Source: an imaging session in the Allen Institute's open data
# Inhibitory cells that rise when the pictures stop, and rise twice as much after an hour

Near the surface of this mouse's primary visual cortex, two thirds of the inhibitory neurons became more active when a picture failed to appear. Slightly deeper, the largest group did the opposite. The balance was not fixed. During one hour with a new set of pictures, the rise at a missing picture doubled, and the share of cells showing it grew from about a quarter to about half.

That looks like a circuit learning to expect the next picture. But when the pictures ended for good, the same cells rose and, though fading, stayed up for five minutes, with no trace of the rhythm they had just been following. The simplest reading is that pictures come to hold these cells down, and that a blank screen releases them more strongly as the hour goes on.

## The circuit and the experiment

Cortical inhibition comes from several families of neurons. Parvalbumin cells inhibit the cell bodies of excitatory neurons, and somatostatin cells inhibit their dendrites. VIP cells mainly inhibit somatostatin cells, which inhibit them in return. Layer 1, the outermost layer, is dominated by a fourth family that includes neurogliaform cells. Here all the families were targeted together with the calcium indicator jGCaMP8s. They can be compared side by side, but no cell's family is known.

The recording, from the Allen Institute, followed 531 inhibitory neurons in a five-month-old female mouse. They lay in eight planes, each 400 µm wide, from 32 to 288 µm deep, roughly layers 1 to 3. Each was sampled about 9.5 times a second, and cells seen in two planes were counted once. Response sizes are percentages of a cell's typical fluorescence during the task.

A natural image flashed for a quarter of a second every three quarters of a second, with grey in between. It repeated until it changed to another of eight images, and a lick after the change earned water. On 188 occasions a flash was left out. In the protocol, this session introduces images the mouse was not trained on. Five minutes of grey came before and after the hour-long task, and a short film, played ten times, ended the session.

## 1. A missing image splits inhibition in two

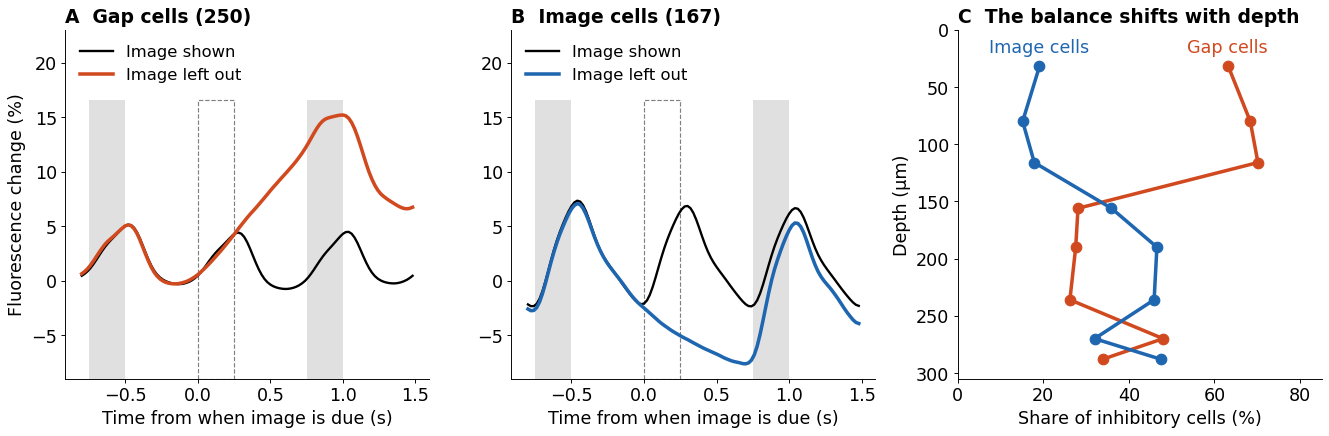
*Average responses of the two groups (A, B) and their share at each depth (C). Grey bars are images; the dashed box is the image that was shown or left out.*

When an image was left out, 250 cells (47%) climbed steadily, by a median of 8.6% towards the end of the gap. I call these gap cells. Another 167 (31%) sank, by 5.7%, and I call them image cells. The remaining 114 did neither reliably. The two groups are the ends of a continuum, but a cell's place on it was very consistent: responses to odd and even omissions correlated at 0.97 across cells. Ordinary flashes treated as if they were omissions never yielded more than two gap cells.

Gap cells made up 67% of the cells between 32 and 116 µm and 33% of those from 156 µm down. Image cells went the other way, from 17% to 41%. The switch was abrupt, although the plane at 270 µm was a partial exception, with 48% gap cells. Within a plane the groups were intermingled, and a cell's response said almost nothing about its nearest neighbour's (correlation 0.04).

Image cells responded within about 50 ms of a flash. Gap cells also appear to respond to each flash, but the omissions show that this is largely misleading. Over the first quarter second they rose by 3.0% with the image and by 2.7% without it. They were already climbing, and the image's main effect was to end the climb about 0.3 s after it appeared. This average hides some variety: at first, the image excited 28% of gap cells and suppressed 27%.

Glow from the surrounding mesh of fibres, the neuropil, does not explain the split. With deliberately heavier subtraction of that glow, 92% of gap cells kept their rise and the depth difference remained. Early excitation of gap cells was less secure, falling to 8% of them.

Other work shows that high-contrast patterns suppress VIP cells and drive somatostatin cells (Millman et al., 2020). So a plausible mechanism is that each picture recruits image cells, some of which inhibit gap cells until the screen has been blank for a while. Gap cells are unlikely to be only VIP cells, however. They were 63% of the cells at 32 µm, whereas VIP cells are about a tenth of layer 1 neurons in somatosensory cortex (Machold et al., 2023). Layer 1 neurogliaform cells, reported to prefer low contrast (Huang et al., 2024, a preprint), are my guess for many of the rest.

## 2. The gap response doubles within the hour

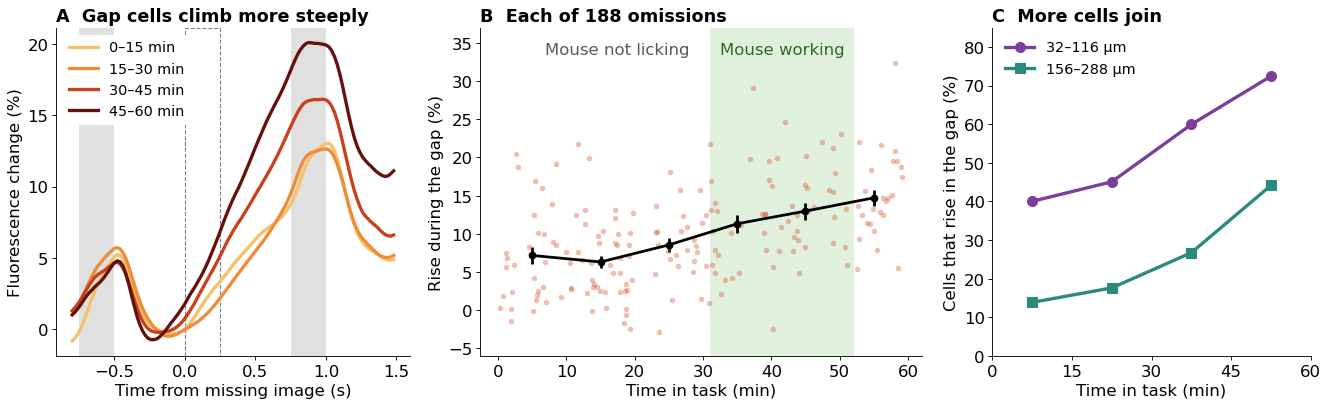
*Gap cells in each quarter of the task (A) and at every omission (B; black shows ten-minute means with standard errors). C shows the share of cells with a reliable rise in each quarter.*

Across the four quarters of the task, gap cells rose on average by 7.2%, 7.0%, 11.3% and 14.9% during an omission. Judged on equal numbers of omissions, the share of all cells with a reliable rise went from 24% to 56%. It grew from 40% to 72% in the upper three planes, and it tripled, from 14% to 44%, in the deeper five. The trend did not depend on picking out gap cells, since the average of all 531 cells showed it too (rank correlation with time 0.46). Even image cells shifted upwards, their fall shrinking from 8.3% to 4.6%.

The cells were not simply becoming more responsive. The population's response to ordinary flashes slipped from 5.8% to 5.1% over the same period. Wheel speed does not account for the growth either, although the mouse was seldom completely still late in the task. On omissions with no licking and little wheel movement, the rise went from 8.4% to 15.2%. The focus drifted by 4.5 to 11 µm during the session, but the 84 gap cells whose brightness held steady went from 5.7% to 13.7%. The neuropil showed a growing rise as well, which may explain much of the shift in image cells. After heavier subtraction, the gap cells' own rise still grew 1.8-fold, and the share of rising cells reached 46%.

VIP cells are known to be driven by novel images, and to ramp up during omissions when the images are familiar (Garrett et al., 2020). That comparison was between sessions. If these images were indeed new to the mouse, this recording suggests that part of the shift can happen within the first hour, across a broad population of inhibitory cells. One possible mechanism is that repeated exposure weakens the excitation that images give to gap cells, leaving inhibition and the release from it to dominate.

Familiarity is only one candidate, though. Most of the growth came in the second half hour, when the mouse also began to earn rewards steadily. The rise averaged 7.2% before that working spell, 12.2% during it and 15.0% after the mouse had quit. It therefore did not need ongoing effort, but reward or a slow shift in arousal could have set it off. Electrical recordings in this task have also found steeper ramps with novel images, which points the other way (Nitzan and Buzsáki, 2025).

## 3. Gap cells stay up long after any picture is due

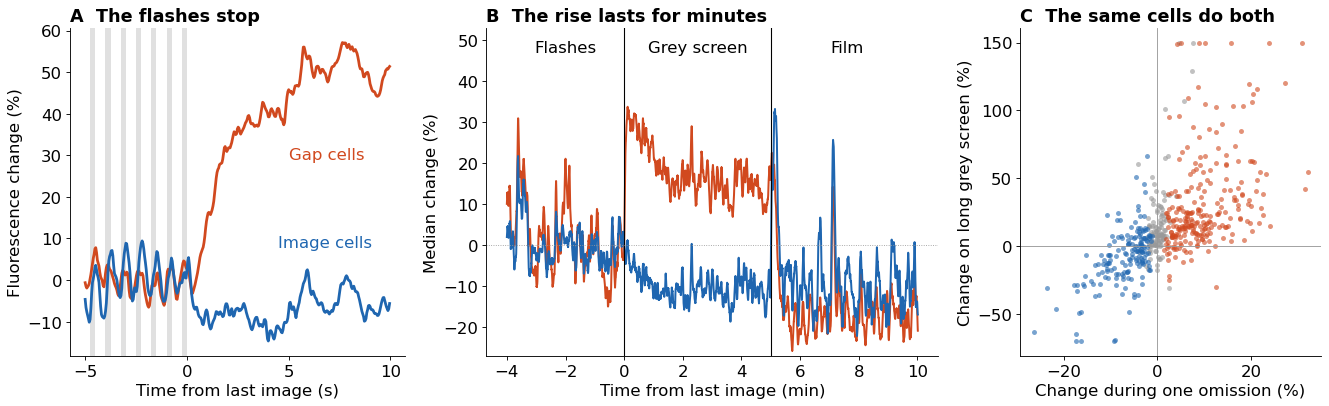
*The end of the task, as group averages over seconds (A) and group medians over minutes (B). Each dot in C is a cell; 11 extreme values are drawn at the limits.*

A cell that signals a broken prediction should respond around the time the picture was due, and then settle. The end of the task offers a test, because the screen simply stays grey. Gap cells began their usual climb and kept going, reaching an average of about 40% within five seconds. Over the first two minutes, 91% of them were above their level in the last two minutes of flashes, by a median of 20%. In the fifth minute they were still 13% up. Image cells fell by 7% over the first two minutes.

This happened only once, but the step was twice the largest found at any point within the task. Wheel speed hardly changed, from 2.0 to 2.4 cm/s. A cell's response to a single missing flash predicted its level over minutes of grey (rank correlation 0.69), and this held within every plane.

Gap cells did not keep the beat. Their oscillation at the flash rate dropped from 3.3% over the last ten flashes to 0.5% over the next ten empty slots, the same as much later in the grey period. The film, which has no blank intervals, then lowered 95% of them, by a median of 32 percentage points once the first showing was over.

These results favour release from visual suppression over a timed error signal. They agree with the finding that spiking in visual cortex ramps straight through an omission without marking the expected moment (Nitzan and Buzsáki, 2025).

Two observations show that suppression by pictures is not the whole story. When the flashes first began, gap cells barely changed their average level (−1%), while image cells rose by 17%. So either the suppression built up during the hour, or the final rise includes a long rebound. Also, gap cells stayed high for the first ten seconds of the film while the mouse walked, and a later burst of walking briefly lifted them again. Behavioural state can apparently override the screen.

Nor are the two groups a simple seesaw. While the film held gap cells down, the median image cell was 3 points below its level on grey, although a fifth of them rose by more than 20. And the pictures that kept image cells highest tended to keep gap cells highest too (correlation 0.68 across the eight). The suppression may come from only a subset of image cells, or from elsewhere.

## 4. A changed image excites both groups, then pushes them apart

Inhibitory cells responded twice as strongly to a changed image as to the repeat just before it, 9.6% against 4.7%. The increase was reliable in 80% of cells, or about half after heavier neuropil subtraction, and was similar on trials without licking. It was gone by the second showing. In proportion, the boost was largest near the surface, 2.4-fold at 32 µm against 1.7-fold at 288 µm, though it added about five percentage points at both depths. Adaptation specific to the repeated image probably explains the boost, with a different image arriving through inputs that are still fresh.

A slower effect followed. Between 1.5 and 3 s after a change, gap cells were 1.5% below their earlier level, while image cells were 1.9% above theirs. The more a cell rose during omissions, the more it sank after changes (rank correlation −0.58, using 150 changes with no licks or omissions nearby). During long runs of one image, the two groups crept in the opposite directions. This fits the idea that a fresh image recruits extra inhibition onto gap cells, which then wears off with repetition.

The response to a gap itself changed little. An omission within two flashes of a change raised gap cells by 7.8%, against 11.3% after ten or more repeats, but just after a change they were sinking even when the image was shown. Measured against ordinary flashes equally far from a change, the two rises were 10.1% and 11.4%, and not reliably different.

## 5. The change signal survives when the mouse stops working

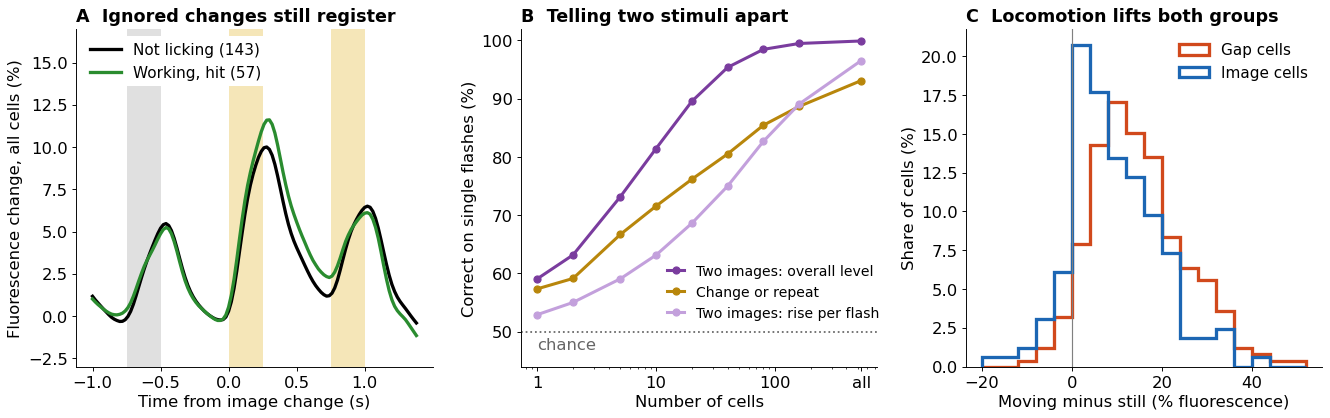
*A: the response to a change (yellow bars are the new image), with numbers of trials in brackets; changes soon after an omission are left out. B: accuracy on held-out flashes as cells are added, for a change against a repeat and for one repeated image against another. C: the effect of locomotion on individual cells; three lie off the scale.*

The mouse behaved unusually. It caught 4 of 25 changes in the first five minutes, and then none of the next 151, licking only twice in 26 minutes. At minute 31 it abruptly started working and caught 61 of 93, while licking at only about 9% of late repeats. At minute 52 it stopped again and ignored the last 46.

The inhibitory population registered changes throughout. Its response was 9.0% during the long idle spell and 10.3% on hits, a small difference (p = 0.01) that could reflect arousal or the movement itself. A weighted sum of the cells' responses told a change from a repeat on 95% of held-out flashes in both periods. Weights learned only from the idle spell were also 95% correct during work.

Within the working spell, the same signal separated hits from misses only weakly (0.62 on a scale where 0.5 is chance and 1 is perfect; p = 0.07). The evidence needed for the task was thus present in visual cortex while the mouse ignored it. Whatever switched the behaviour on may have acted further downstream, although the excitatory cells that carry this area's output were not recorded.

## 6. A few dozen cells can tell the images apart

Ten randomly chosen cells told a change from a repeat 71% of the time, and 40 cells reached 80%, against a chance level of 50%. Telling two images apart was nearly as easy. From their rise at a single flash, ten cells scored 70% on a first showing and 63% on a repeat. Naming one of all eight images from that rise took more cells. Ten scored 24%, 40 cells 40%, 160 cells 69% and the full population 90%, against a chance level of 12.5%.

The rise understates the cells' preferences, because each image also set a level that carried over from one repeat to the next, probably in part because calcium signals fade slowly. From their overall level, ten cells told two images apart 82% of the time, and 40 cells named the right one of eight about 80% of the time. Depending on depth, image identity explained 8–19% of a typical cell's variation in level, against 1–4% of the variation in its rise.

Deeper cells carried more on both measures. Using the rise, forty cells from any of the upper three planes named the image 29–32% of the time, and forty from any of the lowest three 44–49%, although noise was similar at all depths.

The rise in the neuropil alone identified the image 81% of the time, so the information is widespread in the local inhibitory fibres. Subtracting it more heavily still left the cell bodies at 88%. A likely explanation is that each inhibitory cell pools many differently tuned excitatory inputs, so that it responds broadly but keeps a consistent bias towards some images.

## 7. Locomotion lifts both groups, and superficial gap cells for longer

The mouse mostly shuffled, exceeding 5 cm/s for only 11% of the task. Even so, 89% of cells were reliably more active when it moved (77% after heavier neuropil subtraction), and just seven cells were reliably less active. Compared with stillness, moving raised the median gap cell by 14% and the median image cell by 8%. Across all cells, nine in ten lay between roughly no change and 27%. Movement also enlarged the average flash response, from 4.3% to 6.0%, with a reliable gain in half the cells and a loss in 5%.

The link between speed and later activity fell to half its peak after about 3.2 s in gap cells and 1.9 s in image cells. The difference came from gap cells in the upper three planes, at 4.0 s; deeper gap cells, at 2.0 s, resembled image cells. Ten cells tracked wheel speed in held-out data with a correlation of 0.42, and all cells together with 0.73. Motion of the brain is an unlikely cause, because it should brighten some cells and dim others. Cells that brightened and cells that dimmed as the focus drifted both rose with locomotion.

Locomotion is known to activate VIP, somatostatin and parvalbumin cells alike during visual stimulation (Pakan et al., 2016). Here it moved the two groups in the same direction, while a blank screen moved them in opposite directions. A shared arousal input, perhaps acetylcholine or noradrenaline, would explain this, though neither these transmitters nor the pupil were measured for this account.

## What this suggests about the circuit

In this one mouse, inhibition did not switch off when the picture disappeared. It passed from a mostly deeper group, which carried more information about the image, to a mostly superficial group that was more sensitive to movement. The second group's rise began within a second, could last for minutes, and strengthened over an hour. That the first group directly inhibits the second is an inference from other work, and their activity here fits it only in part. Whether the strengthening reflects growing familiarity remains a guess, which would be weakened if the same growth appeared in sessions with well-known images.

